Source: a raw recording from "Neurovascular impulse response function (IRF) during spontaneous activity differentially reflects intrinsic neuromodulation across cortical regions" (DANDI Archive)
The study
The authors use widefield imaging of dorsal cortex in awake, head-fixed mice to ask whether the coupling between spontaneous neuronal activity and haemodynamics depends on neuromodulation. Single cells are not resolved.

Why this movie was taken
It is one of many recordings of spontaneous activity; some mice were recorded before and after noradrenergic receptor blockade. This is a female Thy1-jRGECO1a mouse (Thy1_301; file genotype GRAB_NE, sensor not shown) with a cannula and a window over one hemisphere, 40 to 50 min after injection. Left: neuronal calcium (jRGECO1a), -10.2 to +19.7% dF/F. Right: total haemoglobin (blood volume, from reflectance), -3.1 to +2.7 µM. Both show the same field, anterior up (possibly rotated or mirrored), as change from each pixel's clip median; brighter is more. The 54 s excerpt has 181 frames, 0.3 s apart; every second haemoglobin frame is interpolated. No stimulus is listed. Pupil stays at 18-19% of eye diameter; whisking rises slightly at 6-10 s and 40-42 s; body movement stays near its median. Calcium was corrected for haemoglobin absorption, but vessel artefacts can remain; motion and bleaching were not corrected for this clip. Spatial scale is not recorded. The clip was not chosen for its content.

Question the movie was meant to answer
Under noradrenergic blockade, how do spontaneous calcium and blood volume vary across the cortex, and how are they related?

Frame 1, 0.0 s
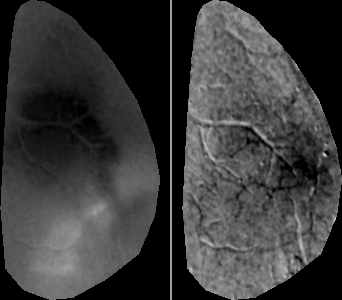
The system is one hemisphere of awake mouse dorsal cortex, its pyramidal neurons and the vessels that feed them. Thy1-driven jRGECO1a reports calcium entering mainly excitatory cells as they fire, pooled over thousands of cell bodies and neurites. In other work, active neurons, interneurons and astrocytes signal to arteriolar smooth muscle, and blood signals in awake mouse cortex follow spontaneous firing by about 2 s [PMC9235295]. Locus coeruleus axons release noradrenaline widely, altering neuronal excitability and, through adrenergic receptors, vessel tone. With those receptors blocked, the recording asks how closely blood volume still follows calcium.

Neurons in a broad central territory, probably limb sensorimotor cortex, sit well below their clip median, while posterior patches, perhaps visual and neighbouring association areas, are more active. Blood volume does not mirror this split: it is below its median almost everywhere, by about 1 µM on average, even over the active posterior patches, and lowest in a lateral patch and along some vessels. Given the expected lag, that mismatch in one frame cannot show uncoupling. Paired bright and dark vessel edges suggest slight brain displacement rather than dilation. The small, steady pupil and little movement fit quiet wakefulness or drowsiness, since still, head-fixed mice often fall asleep [PMC8802326], though the blocker could itself affect pupil size.

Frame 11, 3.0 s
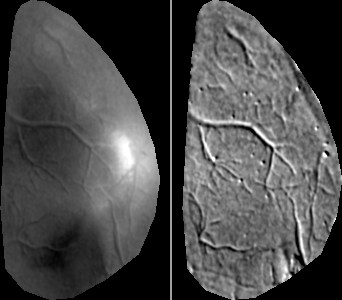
Different cortical territories take turns being active and quiet, each for a fraction of a second to about 1.5 s. The dark central territory at 0.0 s was thus a passing trough rather than a lasting regional division. Its neurons rebound by 0.3 s, most strongly along a lateral strip; a posterior patch at 0.9 s and then an anterolateral one brighten as that strip falls into its own trough from 1.2 s, which lasts to 2.7 s. By 3.0 s a compact lateral population, probably face or whisker somatosensory cortex, fires strongly just beside and partly over that trough, while posterior cortex is low. Recurrent and thalamocortical excitation followed by reduced drive or inhibition could produce this alternation; no marked whisking accompanies it.

Blood volume changes more slowly: the lateral deficit begins to lift by about 0.6 to 0.9 s and is nearly gone by 3.0 s. That is only 0.3 to 0.6 s after the strip's rise, early for a neurovascular response, so recovery from an earlier constriction probably contributes; the strip's firing may have added to it later. The new calcium focus has no matching increase yet, as expected this early. The sharper paired vessel edges in both signals probably reflect brain movement.

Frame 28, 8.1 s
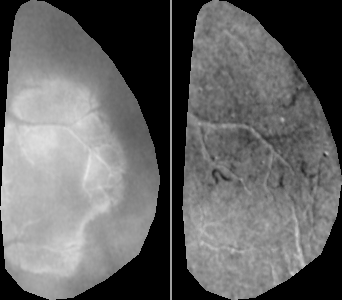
Lateral neurons first fire a large burst, then a broad medial population becomes active together. The focus seen at 3.0 s spreads over the lateral strip and peaks at 3.3 to 3.6 s, then falls by 3.9 s. Lateral, anterolateral and posterior patches keep taking turns, with smaller strip activity at 5.4 and 6.3 s and a strip trough by 7.5 s. At 7.8 s activity returns in the medial part of that strip and a patch anterior to it, and by 8.1 s jRGECO1a is raised across probable limb sensorimotor, retrosplenial and posterior medial cortex. The abrupt, lobed lateral limit may follow areal borders, suggesting shared thalamic or long-range cortical drive. Whisking is slightly raised, so a brief arousal shift may contribute, although the pupil stays small.

Vessels respond more slowly. A mid-hemisphere branching vessel, probably an arteriole, stands out from 3.9 to 6.3 s and blood volume around it peaks near 4.8 s, about 1.5 s after the burst, which suggests delayed dilation added to a climb already under way. The rise then reverses, and at 8.1 s central blood volume is low with several vessel segments darkened, suggesting constriction. That decline precedes the broad calcium rise, so that rise cannot have started it; any response to the rise should come later.

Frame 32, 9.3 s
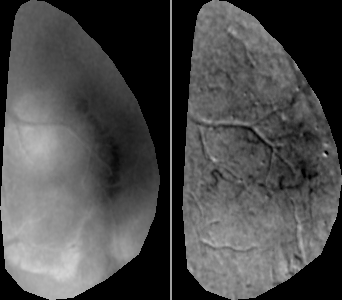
The broad medial co-activation breaks up within about a second, from its lateral side inward. At 8.4 s activity concentrates in a medial focus just behind the transverse vessel, probably hindlimb or trunk sensorimotor cortex, while the lateral lobes already fade. The focus weakens after 8.7 s. By 9.0-9.3 s neurons along the former lateral margin, among those raised at 8.1 s, are in a deep trough, whereas posterior medial cortex stays active. Recruited inhibition, adaptation or withdrawn thalamocortical drive could silence cells that have just fired; areas evidently leave the shared state at different times.

Blood volume does not rise under the medial activity, though 1.2 s may be too early for a peak. Instead the central-lateral deficit deepens, with darker lateral vessel segments, and now partly overlaps the calcium trough. Because this decline began before the trough, it more likely reflects constriction or recoil after earlier lateral firing or quiet than a response to it. Paired vessel edges at 9.3 s again suggest slight brain movement.

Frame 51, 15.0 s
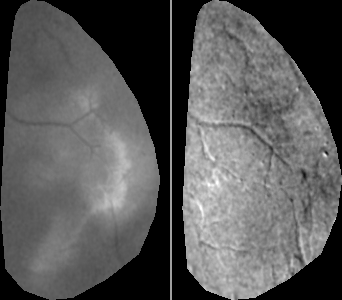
Neurons in the lateral strip stay unusually quiet for about 3 s, then return to activity in stages. Their calcium trough lasts from 9.0 to 12.0 s, longer than the earlier turns. Posterior medial firing persists to 10.2 s and fades by 11.1 s. At 12.3 to 12.9 s far-lateral and anterolateral neurons fire, spreading over the front of the strip; the strip falls back at 13.2 s, fires again at 13.5 to 13.8 s, and fires at 15.0 s with a weaker band running posteromedially. Withdrawn thalamocortical drive or sustained inhibition, then renewed excitation, could explain this.

Blood volume partly follows calcium. The lateral deficit deepens and spreads anteriorly to 12.0 s, reaching about 3 µM below median, then climbs steadily and has largely recovered by 15.0 s. Reduced neuronal drive probably helped sustain the constriction, although the deficit began before the trough. Recovery begins almost together with the 12.3 s firing, too early to be wholly a response to it, so vasomotion or vascular rebound probably contributes; the firing at 12.3 to 13.8 s may have strengthened it. Medial and posterior vessels gain haemoglobin at 12.0 to 14.1 s, perhaps a late response to the 8 to 10 s co-activation.

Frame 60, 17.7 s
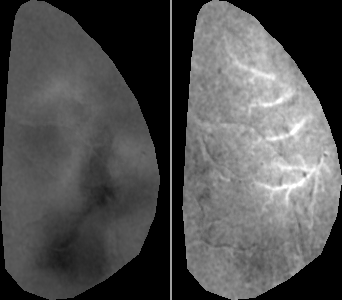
The lateral strip fires its largest burst so far at 15.3 s, together with a posteromedial band and much of central cortex, and is near its median again by 15.9 s. Neurons then alternate rapidly: central cortex is low at 15.9 s, active at 16.2 s and low again at 16.8 s, perhaps a slow cortical rhythm of quiet wakefulness or drowsiness. Posterior neurons take part until 15.9 s, fall silent, and fall lower by 17.7 s, when the posterior strip is also in a trough.

Lateral pial arterioles are probably dilating together. From 15.6 to 15.9 s individual lateral branches begin to stand out, and by 17.7 s several trees that taper toward the midline, probably middle cerebral artery branches, are filled. Neurovascular signals relaxing arteriolar muscle could account for this lag. But lateral blood volume had been climbing since 12.3 s and does not visibly accelerate after the burst, so the burst probably reinforced a dilation already under way from earlier, smaller bursts or slow vasomotion. Anterior branches over less active cortex fill too, which suggests conducted dilation. Posterior blood volume declines despite the firing there at 15.3 to 15.9 s, so the vascular response is regionally uneven.

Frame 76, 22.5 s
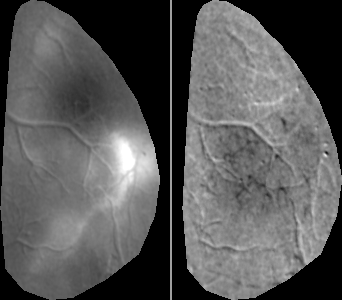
The lateral arterioles lose their dilation even though the neurons beside them fire strongly again. The strip drops into a deep trough at 18.3 s, fires strongly at 18.6 to 18.9 s, fades by 19.2 s and borders a trough at 20.1 s, as an anterolateral group takes over. An arc of neurons then activates at 21.0 s. At 21.9 to 22.2 s posterior neurons and the strip's rear border fire first, and by 22.5 s the lateral focus is strong with a posteromedial band fading behind it. The same band joined the strip at 15.3 s, suggesting a shared thalamocortical or corticocortical circuit, but here posterior cells lead.

Haemoglobin in the lateral branches is highest near 18.6 s, wanes by 20.1 s and is nearly gone by 21.6 s; one anterior branch outlasts them. The 18.6 s firing brings no second rise 1.5 to 3 s later. Slow vasomotion, a refractory vessel response or a ceiling on dilation could explain this.

Central blood volume falls from about 19.5 s and passes below its median by 21.3 s, following a quieter period in medial neurons from about 19.2 s but overlapping that territory only partly. It deepens as calcium recovers there, consistent with delayed constriction. The transverse vessel brightens in both signals, probably from brain movement.

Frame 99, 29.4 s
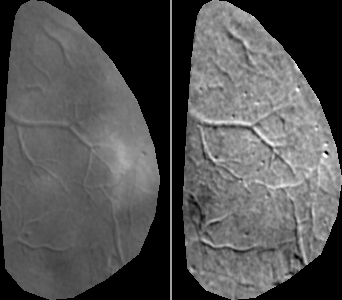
Lateral-strip neurons now fire in a train. After a burst at 22.5 to 22.8 s and a dip at 23.7 s they fire at 24.0, 24.9, 25.5, 26.1, 26.7, 27.3 and 28.2 s, with brief falls to or below median between, most of them 0.6 to 0.9 s apart. Rhythmic thalamocortical drive or recurrent excitation ended by inhibition could produce this.

Vessels beside them give the best spatial match so far for delayed coupling. Blood volume in the strip starts to rise at about 25.2 s and peaks near 27.6 s, when it fills the mid-hemisphere arteriole crossing this territory and the surrounding tissue, about 1 µM above its level at the train's start. That lag suits dilation summed over successive bursts. However, it declines from 27.9 s while bursts continue to 28.5 s, and the rise extends medially beyond the active cells, so vasomotion or conducted dilation probably contributes.

The link with quiet is weak: an anterolateral blood-volume dip is already present at 24.6 s, before most of the neuronal trough of 24.9 to 27.0 s. Posterior neurons, perhaps visual, fire at 25.8 to 26.4 s, fall low at 27.3 to 27.6 s and fire again at 28.2 s, yet blood volume there declines. A posteromedial deficit deepens from about 26 s to 29.4 s without a matching calcium trough. Sharpened vessel edges suggest brain movement.

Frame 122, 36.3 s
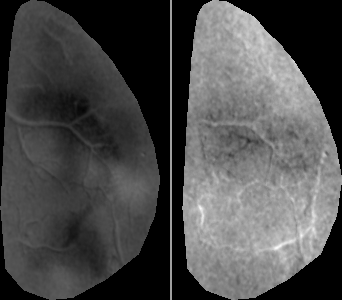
The lateral strip fires two large bursts, falls silent, and its vessels follow both changes. Posterior neurons, perhaps visual, are active at 30.6 s; the strip fires strongly at 31.2 s with posterior neurons again at 31.5 s, and the strip fires once more at 32.1 s. Most of the hemisphere is quiet at 32.7 to 33.0 s except a posteromedial patch. Anterolateral neurons fire at 33.6 to 33.9 s while the strip enters a deep trough that lasts to 35.1 s and reaches posterior cortex, suggesting withdrawn excitatory drive or sustained inhibition. At 35.7 s the outer strip fires briefly and alone, then falls low again.

Blood volume in the strip rises by about 1 µM from 31.8 s to 34.2 s, roughly 2 s after the bursts, then falls below median by 36.3 s, about 2 s after the trough set in. This two-sided match favours coupling persisting under blockade. Elsewhere the match is poorer. Anterior vessels fill to 33.6 s, but had been rising since 28 s. Posterior arterioles fill strongly by 35.1 to 36.3 s, yet posterior blood volume turned upward near 31 s, before the 33.0 s activity, so the 30.6 to 31.5 s firing or travelling vasomotion fits better. A medial deficit present since 30 s joins the lateral one.

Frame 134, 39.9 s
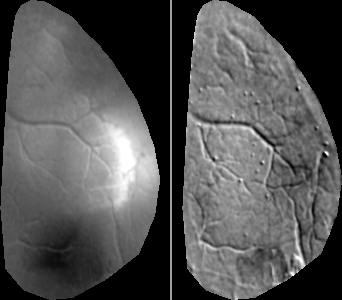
Lateral-strip neurons go from recurrent quiet to another strong burst. jRGECO1a there is deeply reduced at 36.9 and 38.1 s, partly relieved in between, while anteromedial cortex is more active. At 38.4 s the medial part of the strip lights up briefly as one lobed patch, perhaps a block of barrel cortex. By 39.3 s neurons medial and posterior to the strip activate, the strip dips at 39.6 s, and at 39.9 s it fires strongly, though over less cortex than at 15.3, 31.2 or 32.1 s. Renewed thalamocortical and recurrent excitation, perhaps after recovery from adaptation, could drive it. Whisking is reported to rise at about 40 s, so the burst could accompany its onset if this is whisker cortex. Posterior neurons stay in a trough.

Vessels still seem to reflect earlier activity. Posterior dilation fades from 36.9 s and a small posterior deficit remains at 39.3 s, plausibly a delayed response to the low activity from 34.8 s. The central deficit lifts medially but deepens laterally to about 1 µM below median, where neurons had been quiet, again fitting lagged constriction, though travelling vasomotion remains possible. No lateral increase accompanies the burst yet, as expected; sharp paired vessel edges at 39.9 s suggest movement.

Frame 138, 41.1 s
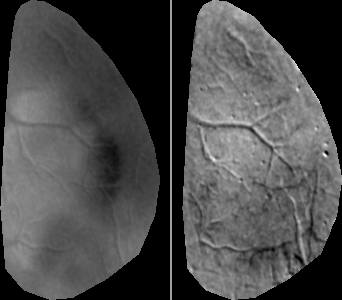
The strong lateral-strip burst ends in suppression. jRGECO1a in the strip drops sharply by 40.2 s, stays moderately raised to 40.5 s, then falls below median by 40.8 s and deeper by 41.1 s. An undershoot where firing was strongest suggests recruited inhibition, adaptation or withdrawn thalamocortical drive, not just sensor decay. Posterior neurons partly recover by 40.5 s, and a medial group just anterior to the transverse vessel, probably sensorimotor, activates, so excitation shifts medially. Whisking is reported to be slightly raised, but these opposite regional changes argue against uniform arousal.

Blood volume moves the other way. The lateral deficit eases by 40.8-41.1 s, about a second after the burst, perhaps an early dilation, though no clear arteriolar filling is seen. The posterior deficit spreads anteriorly and posterior vessel segments darken as calcium there recovers, consistent with delayed constriction after the long posterior trough; travelling vasomotion remains possible. The transverse vessel's edge contrast reverses, indicating brain movement, so its brightening is not evidence of dilation.

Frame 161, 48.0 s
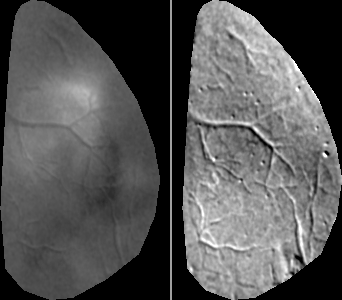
Lateral-strip neurons alternate between deep silence and two strong bursts. The trough that followed the 39.9 s burst deepens at 42.3 to 42.9 s. Posterior strip neurons alone recover at 43.2 s, and by 44.4 s the trough spans strip and probable sensorimotor cortex. At 44.7 to 45.0 s the strip and an anterolateral group fire together strongly; they fall below median from 45.6 s, anterolaterally most. The strip fires again at 46.8 s with a weaker frontal focus, and by 48.0 s activity lies anteromedially, in cells recently silent. Recovery from inhibition or adaptation could prime such bursts.

Vessels respond to both firing and quiet. Lateral blood volume, about 1 µM below median at the 39.9 s burst, rises to slightly above it by 42.0 to 42.3 s, so that burst has a delayed sequel of 1 to 1.5 µM even though no arteriolar branch clearly stands out; recovery from the earlier deficit may contribute. A lateral deficit then develops from about 43 s and is deepest at 45.6 to 46.2 s, about 3 s after the long trough, fitting delayed constriction. It continues to deepen through the 44.7 s burst and lifts only partly by 48.0 s. Posterior haemoglobin rises from about 43 s to 48.0 s across the posterior neuronal trough at 43.2 to 43.8 s; modest posterior activity near 42 s, vasomotion or rebound could contribute.

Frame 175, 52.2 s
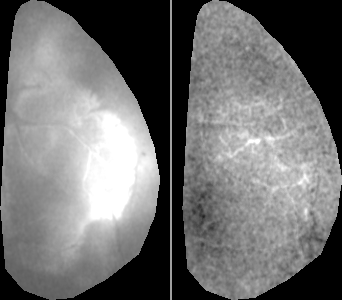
Lateral-strip and posterior neurons fire increasingly strong bursts, separated by a collapse. The strip fires modestly at 48.6 and 49.2 s and falls quiet by 49.5 s, as an arc reaching probable visual cortex activates. It fires strongly at 50.1 s, then posterior cells do at 50.4 to 50.7 s; they fire again at 51.3 to 51.6 s while the front of the strip is already low. At 51.9 s posterior firing stops and the strip and anterior cortex fall into a deep trough. Only 0.3 s later the strip produces its largest burst so far, above the display limit and with most of the hemisphere raised. Rebound from shared silence, recurrent excitation or a thalamic volley could cause this.

Arteriolar filling returns. After the 46.8 s burst the lateral tissue recovers slowly, to about 0.4 µM above median by 49.5 s, without a clear branch. A mid-hemisphere arteriole then fills from about 51.3 s, and lateral branches are clear by 52.2 s, roughly 1.2 to 2.1 s after the 50.1 s burst. Paired vessel edges have faded, so movement is a less likely cause. This lag favours coupling persisting under blockade, but a posteromedial deficit deepens beside the firing posterior neurons, leaving room for vasomotion. The response to the 52.2 s burst is still to come.

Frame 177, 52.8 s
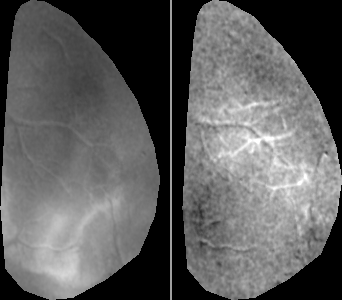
The strip's burst recruits nearly the whole hemisphere, then firing drops almost everywhere. At 52.5 s jRGECO1a is above the display limit in the strip and in a posteromedial extension, probably visual cortex, and is strongly raised over more than four fifths of the hemisphere, the broadest activation of the clip so far. Because posterior cells reach their peak one frame after the strip, excitation may spread through corticocortical or shared thalamic input. By 52.8 s the strip and central cortex are close to their median and anterior cortex is slightly below it, while posterior cells and an arc along the strip's rear border stay moderately active. This fall within 0.3 s is at least as fast as the indicator's usual half-decay of about 0.4 s in mouse visual cortex [PMC4846379], so firing probably stopped abruptly, through recruited inhibition or lost thalamic drive.

Arterioles remain filled while the neurons fall quiet: the mid-hemisphere, lateral and an anterior branch stand out more clearly, although the tissue between them has not yet gained. Because this began by 51.3 to 51.6 s, it fits a lagged response to the 50.1 s burst better than to this one. Paired transverse-vessel edges have returned, so movement may exaggerate some of the brightening. The posteromedial deficit persists.

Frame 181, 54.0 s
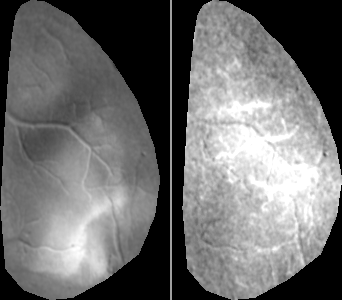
Blood now fills the cortical tissue as well as its arterioles, bringing the highest overall blood volume of the clip. Haemoglobin rises between the central and lateral branches from 53.1 s and exceeds the display limit across much of this territory at 54.0 s, 1.8 s after the 52.2 s burst. This suits delayed dilation of surface and penetrating arterioles, summing responses to the 50.1, 52.2 and 52.5 s activation. The strip's gain is not clearly larger than its climb between 12.0 and 18.6 s, but it starts from above median and spreads more centrally. The posteromedial deficit reverses. Movement sharpens vessel edges at 53.4 to 53.7 s but cannot explain the broad tissue rise. Its spread medially beyond the strip suggests a response to the wider 52.5 s activation, conducted dilation or vasomotion.

Strip neurons fire intensely again at 53.1 s, so the quiet at 52.8 s was only a brief pause. They fade by 53.7 s, and posterior neurons fire at 54.0 s as a central medial trough forms. Coupling probably persists under blockade, but without a pre-drug comparison in this clip its change cannot be judged.

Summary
Excitatory neurons in this cortex fire in shifting regional bursts, mostly a fraction of a second long, probably through recurrent, corticocortical and thalamocortical drive, with inhibition or adaptation ending many of them. Arterioles follow more slowly and less regularly, presumably as signals from active tissue relax or constrict their muscle. The lateral strip, probably somatosensory, bursts at 3.3 s; medial cortex co-activates at 8.1 s; the strip is quiet from 9.0 to 12.0 s, resumes in stages and fires strongly at 15.3 s. Its blood volume falls about 3 µM below median by 12.0 s, then climbs without a break until 18.6 s, lateral arterioles standing out from 15.6 s, and is lost by 21.6 s despite renewed firing at 18.6 s. A train of strip bursts at 24.0-28.2 s, and bursts at 31.2 and 32.1 s followed by silence, are each tracked by strip blood volume. Further strip bursts come at 39.9, 44.7 and 46.8 s. After a trough at 51.9 s, activation at 52.2-52.5 s covers most of the hemisphere, and overall blood volume is highest at 54.0 s.

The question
The movie answers partly. Calcium varies regionally over fractions of a second to several seconds; blood volume varies more slowly, over overlapping but unequal territories. In the strip, blood volume correlates with local calcium best about 3 s later (r about 0.37, beyond every circularly shifted comparison), with clear single cases at 24.0-27.6, 31.2-34.2 and 52.2-54.0 s. Posterior, posteromedial and central cortex show no correlation beyond chance in this excerpt. Coupling therefore probably persists under blockade, but loosely and regionally: several rises were already under way before the burst they seem to follow (15.3, 33.0 s), and the 18.6 and 44.7 s bursts lack clear sequels. For comparison, one pre-injection excerpt from this mouse fluctuates about half as much (calcium 1.8 against 4.0% SD, haemoglobin 0.4 against 0.7 µM) with correlation peaking near 0.9 s; a second mouse's peak is at 0.6 s before and 3.0 s under blockade. But both mice moved more and had larger pupils before injection, so arousal is confounded with the drug. Still, head-fixed mice often fall asleep, and NREM sleep enlarges blood-volume oscillations [PMC7758068]; drowsiness could contribute here.

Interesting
1. Lateral and posterior territories often fire within a second of each other, but neither reliably leads: the strip precedes posterior cells at 31.2, 50.1 and 52.2 s, while posterior cells precede it at 21.9 and 51.3 s. Shared thalamic or common cortical input fits better than a fixed somatosensory-to-visual route. Confidence in the variable order is moderate, in the cause low. Recordings at full frame rate aligned to sensory maps, then silencing either territory or thalamus, would test it.

2. The 39.9 s burst looks as if it had little vascular effect, yet strip blood volume rises 1 to 1.5 µM over the next 2 s from a deep deficit. After the 50.1-53.1 s bursts it rises at least 1.8 µM from above median, and over far more cortex. Prior vessel tone and the extent of firing may therefore decide whether a dilation becomes conspicuous. Confidence is low to moderate, because the last rise exceeds the display limit and is cut off by the clip's end. Optogenetic bursts of matched size delivered at different vessel tone would test this.

3. Posteromedial blood volume falls by about 2 µM between 26 and 30 s while calcium there stays near its median, and falls again beside firing neurons at 50-52 s. Travelling vasomotion, redistribution of blood or vasoconstrictor interneurons invisible to this reporter could be responsible. Confidence in the mismatch is moderate, in any cause low. Two-photon arteriole diameter measurements with interneuron imaging, in longer motion-corrected recordings with sleep scoring, would help.

